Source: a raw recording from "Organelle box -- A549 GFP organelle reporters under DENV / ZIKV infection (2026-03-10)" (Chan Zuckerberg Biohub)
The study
Live human lung adenocarcinoma cells (A549), each well carrying one GFP-tagged organelle marker, were imaged in 3D every 6 h on a spinning-disk confocal under four conditions: two uninfected replicate wells, Dengue virus and Zika virus. The collection allows organelle markers and label-free cell appearance to be compared with and without infection.

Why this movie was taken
It is one of 31 uninfected control fields for this marker (wells A4 and B4; this one is B4), alongside 16 Dengue and 16 Zika fields. It was not chosen for any event. Left: GFP-tagged SLC3A2, a plasma membrane marker, as a maximum projection that may not span the whole cell depth, shown with gamma 0.7 and fixed contrast; the brightest parts can saturate. Right: label-free phase, one plane, reconstructed from brightfield. Scale 0.353 µm per pixel (fluorescence reduced in size). Only 4 frames, at 0, 6, 12 and 18 h after the first frame; cells can move, divide or detach unseen between them. No virus was added to this well; in infected wells filming began a few hours after virus addition. There is no correction for bleaching, drift or focus. Fields of one well may overlap and are not independent replicates.

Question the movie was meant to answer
Without virus, do the SLC3A2 signal and the shape, number and arrangement of the cells change over 18 h, and if so how?

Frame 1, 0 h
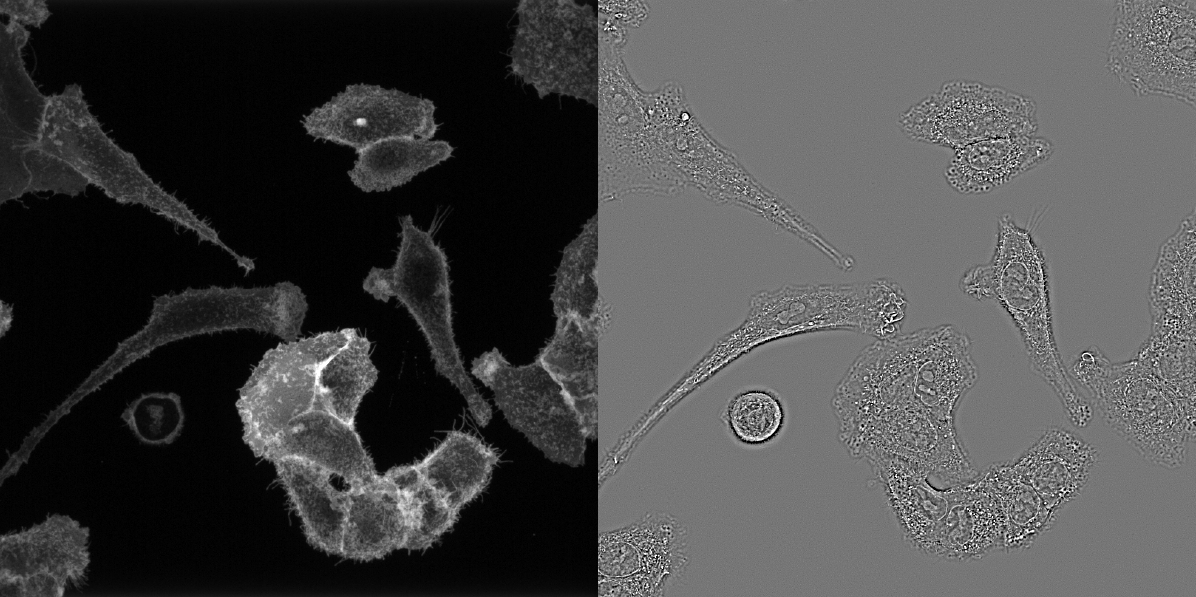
SLC3A2 (CD98 heavy chain) is a single-pass glycoprotein that carries amino acid transporters such as LAT1 and xCT to the cell surface and, in other work, also supports β1-integrin signalling in adhesion and spreading (PMC10562705). Its GFP tag therefore outlines the plasma membrane of these A549 cells, and this well sets the uninfected baseline: how far growth, migration and division alone alter marker and cell shape over 18 h.

The culture is sparse, with about a third of the field covered, so cells have free edges to spread or crawl into. Some form cohesive epithelial islands, where the marker is strongest along contacts, as expected where two membranes abut and stand upright in the projection; this need not mean recruitment. Others are elongated, with a broad, ruffled end and a long, thin tail, a polarity typical of migration, though one frame cannot show direction. Fine spikes around the edges are filopodia or retraction fibres. Mottled surface signal probably reflects membrane folds and microvilli, with some endosomes, while one intense internal spot may be a lysosomal or aggregated pool.

Brightness differs between neighbours, notably in the central island, suggesting unequal expression or cell height. One isolated cell, about 20 µm across, has rounded up, with a SLC3A2 rim, a strong phase edge and a lobed SLC3A2 patch at its centre. It could be mitotic, but a poorly attached cell looks similar, and the patch may be an internal pool or a piece of folded surface.

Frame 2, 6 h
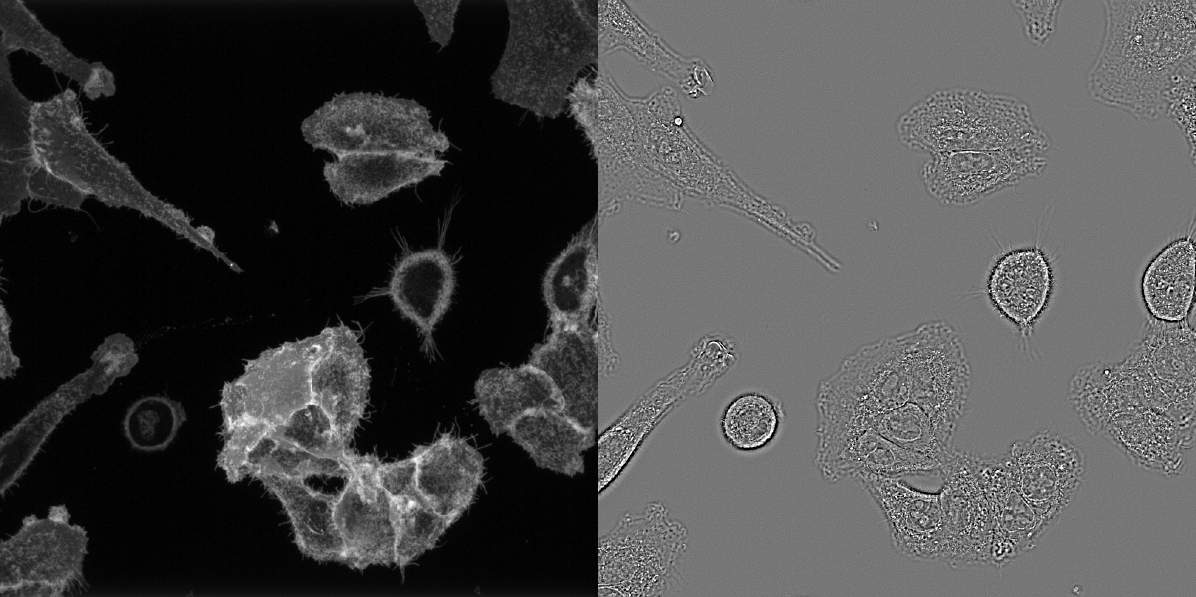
Even without virus, these cells remodel strongly within 6 h. The spindle-shaped cell beside the central island has drawn in its body and tail and become a teardrop, with a SLC3A2 rim, a strong phase edge and bundles of retraction fibres, some where its former side lobe and upper tip lay. This is probably mitotic rounding, in which cortical tension rises while fibres stay anchored to the old footprint; an island cell at the field's edge has also rounded.

The long migratory cell, if it is the same one, has travelled toward its thin end, leaving SLC3A2-positive membrane fragments behind it. Its broad end was therefore trailing, or it reversed polarity, so shape alone misled. The originally round cell is still round and undivided, which argues against an ordinary mitosis (about an hour in most cell lines) and favours arrest, poor adhesion or dying.

The upper pair has lengthened its contact, and its intense internal spot has faded. Both islands show new internal borders, from division or rearrangement. SLC3A2 remains on the cell surface.

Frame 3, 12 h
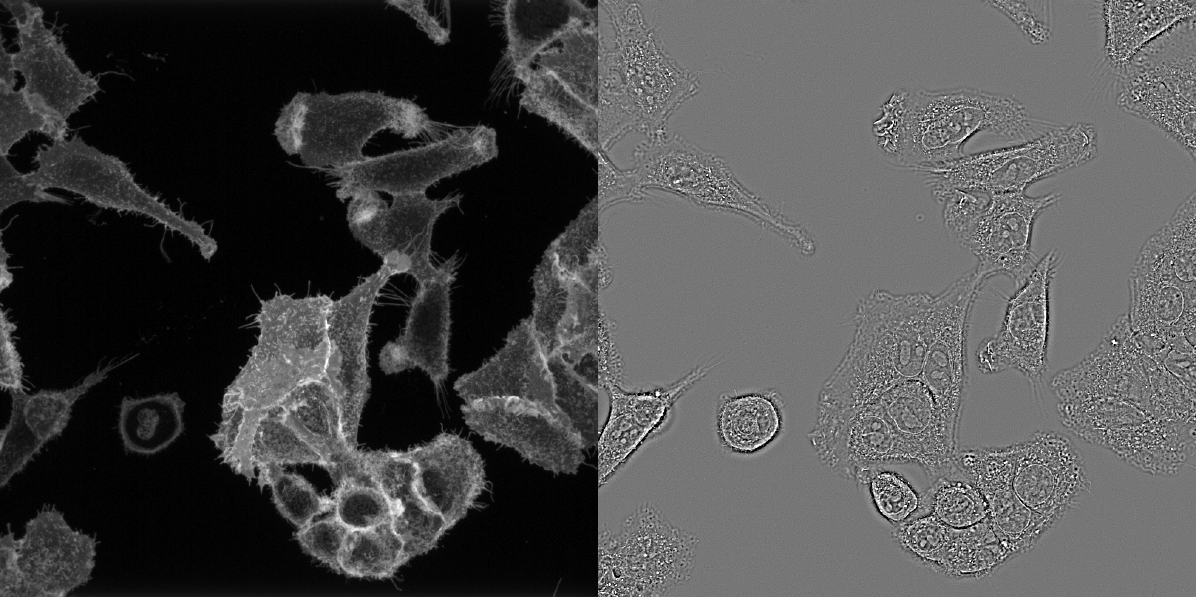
The teardrop cell has probably finished mitosis, which supports the earlier reading. Its site now lies between two separate cells with clear nuclei and similarly dim SLC3A2, one flat with a dorsal ruffle and one spindle-shaped, still linked by fine fibres. The upper pair remains two cells, so the local count has risen by one, although the division itself fell between frames. The pair has partly peeled apart, with fibres spanning the gap and ruffles at cell ends, where folded membrane concentrates SLC3A2: loosened adhesion with renewed motility. A central-island cell has extended an arm to the likely daughters, joining the two groups.

The lower part of that island also seems to have divided, rising from about four nuclei to six within a similar outline, while the gap above it stays open. Two of its cells are compact and thick, yet both show a nucleus, so they are in interphase, perhaps daughters not yet spread rather than cells entering mitosis.

Where the long migratory cell withdrew, two nucleated cells now abut, with fibres pointing back along its old fragment trail. It divided, or another cell joined it from outside the field.

The isolated round cell has not divided but is starting to respread: its outline is angular with small corner protrusions, and its footprint is about a quarter larger. Its central SLC3A2 patch, present from the start, is no new sign of ill health. Loose adhesion now fits better than dying.

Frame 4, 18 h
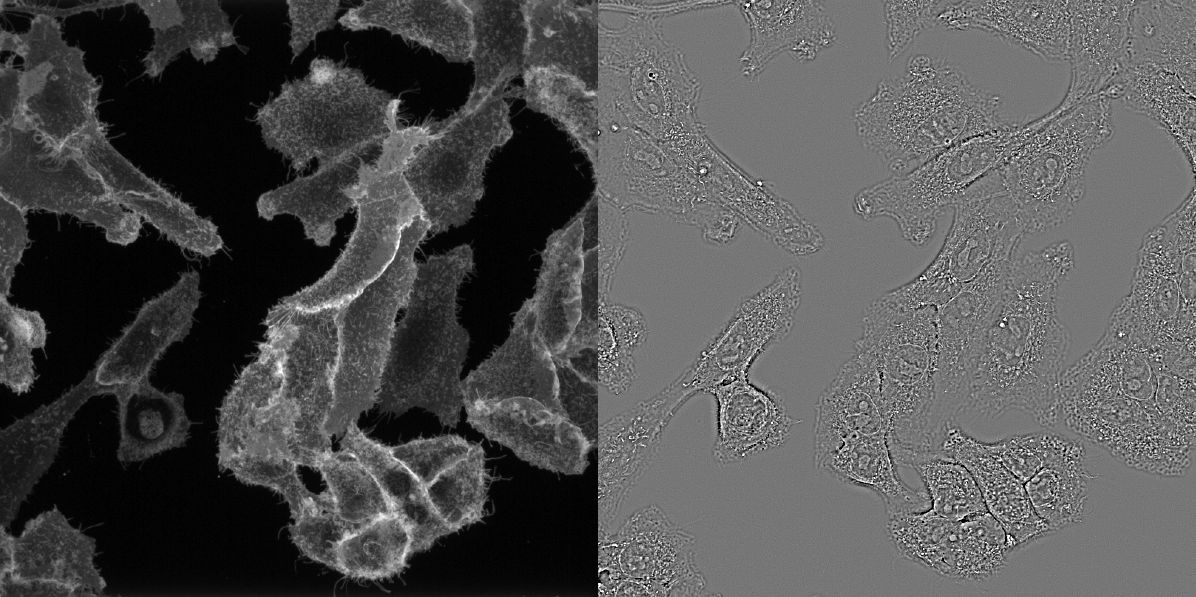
The uninfected culture fills its space fastest in this interval: cells now cover about 56% of the field, against about 40% six hours ago, through spreading, migration and cells crawling in from the edges, while SLC3A2 stays at the surface. The central island has lengthened into a column, and its arm has become a broad bridge whose leading cell overlaps the upper group. The flat bright patches there probably come from stacked membranes adding in the projection, and the bright curved seam from folded or upright membrane, rather than from new marker. The dim spindle-shaped likely daughter has flattened against the column, as expected of a cell settling after division, although identities across 6 h are uncertain.

The compact cells lower in the island are no longer rounded. The lower group still holds about six nuclei, now in flatter cells with well-defined borders, so the earlier gain in number has persisted. The small gap beside it remains.

The long-rounded isolated cell has respread further and put out spikes, and it touches an elongated neighbour, probably one of the pair at the withdrawn cell's site that has advanced back toward the old trail. It keeps its central SLC3A2 patch, and respreading argues against dying; delayed or reversible loss of adhesion fits better.

Over 18 h, shape and arrangement therefore vary far more than marker localisation.

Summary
SLC3A2-GFP marks the surface on which these A549 cells adhere, spread and crawl. In other work SLC3A2 carries amino acid transporters and supports integrin signalling (PMC10562705), but this movie shows only where it sits. At 0 h the sparse culture held cohesive islands, elongated cells with migratory polarity and one round cell. By 6 h a spindle-shaped cell had rounded on retraction fibres, and a long cell had apparently withdrawn, leaving marked membrane fragments. By 12 h two cells lay near the rounded cell's former site, probably its daughters, the upper pair had partly separated, and the lower island had gained nuclei, with two of its cells compact but in interphase. By 18 h those compact cells had flattened, the central island had stretched into a column reaching the upper group, and the long-rounded cell, already loosening its round shape at 12 h, had respread beside a new neighbour. The cells thus alternate between attachment, rounding and movement, while the marker stays mainly on their surface, along contacts, ruffles and fine protrusions.

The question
Largely answered for this field. Without virus, shape and arrangement change strongly, and cells cover more of the field: about 31, 33, 40 and 56% at 0, 6, 12 and 18 h. Three other uninfected fields also fill in (for example 39 to 64%), so this is not peculiar to one field. Cell number rises: the central island goes from about seven visible nuclei to about eleven, and the teardrop cell probably divided between 6 and 12 h. No division was caught, some nuclei may be out of the phase plane, and cells cross the field's edges, so a firm count is not possible. SLC3A2 keeps its surface pattern in all four frames. Its median brightness within the covered area shows no loss and ends about 16% higher (8 to 14% in the other three fields), a small change that cell shape, overlap, incoming cells or focus could explain. Local brightening follows folds, contacts and overlap.

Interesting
1. The isolated round cell stayed round and undivided at 0 and 6 h, began to respread by 12 h and was spread by 18 h, while keeping a central, lobed SLC3A2 signal from the start. This could be reversible adhesion loss, or mitotic delay with exit without division. The respreading is fairly certain if it is the same cell, the cause is not. The probable mitotic teardrop lacked such a patch, but another rounded cell at 6 h had central signal. A DNA marker filmed every few minutes would separate the causes, and optical sections with a lysosome or Golgi marker would show whether the patch is internal or folded surface.

2. The long cell's fragments could be retraction debris or migrasomes, vesicles formed on retraction fibres (PMC5674152). Traces along the trail still remain at 12 h, so some persist for at least 6 h. I favour debris, with low confidence; tetraspanin-4 labelling and faster imaging would test it.

3. Brighter SLC3A2 cells stay grouped in the central island through 18 h beside dimmer neighbours. This may reflect inherited expression, with moderate confidence, or cell height. Lineage tracking with 3D intensity measured against an independent membrane dye would distinguish them.

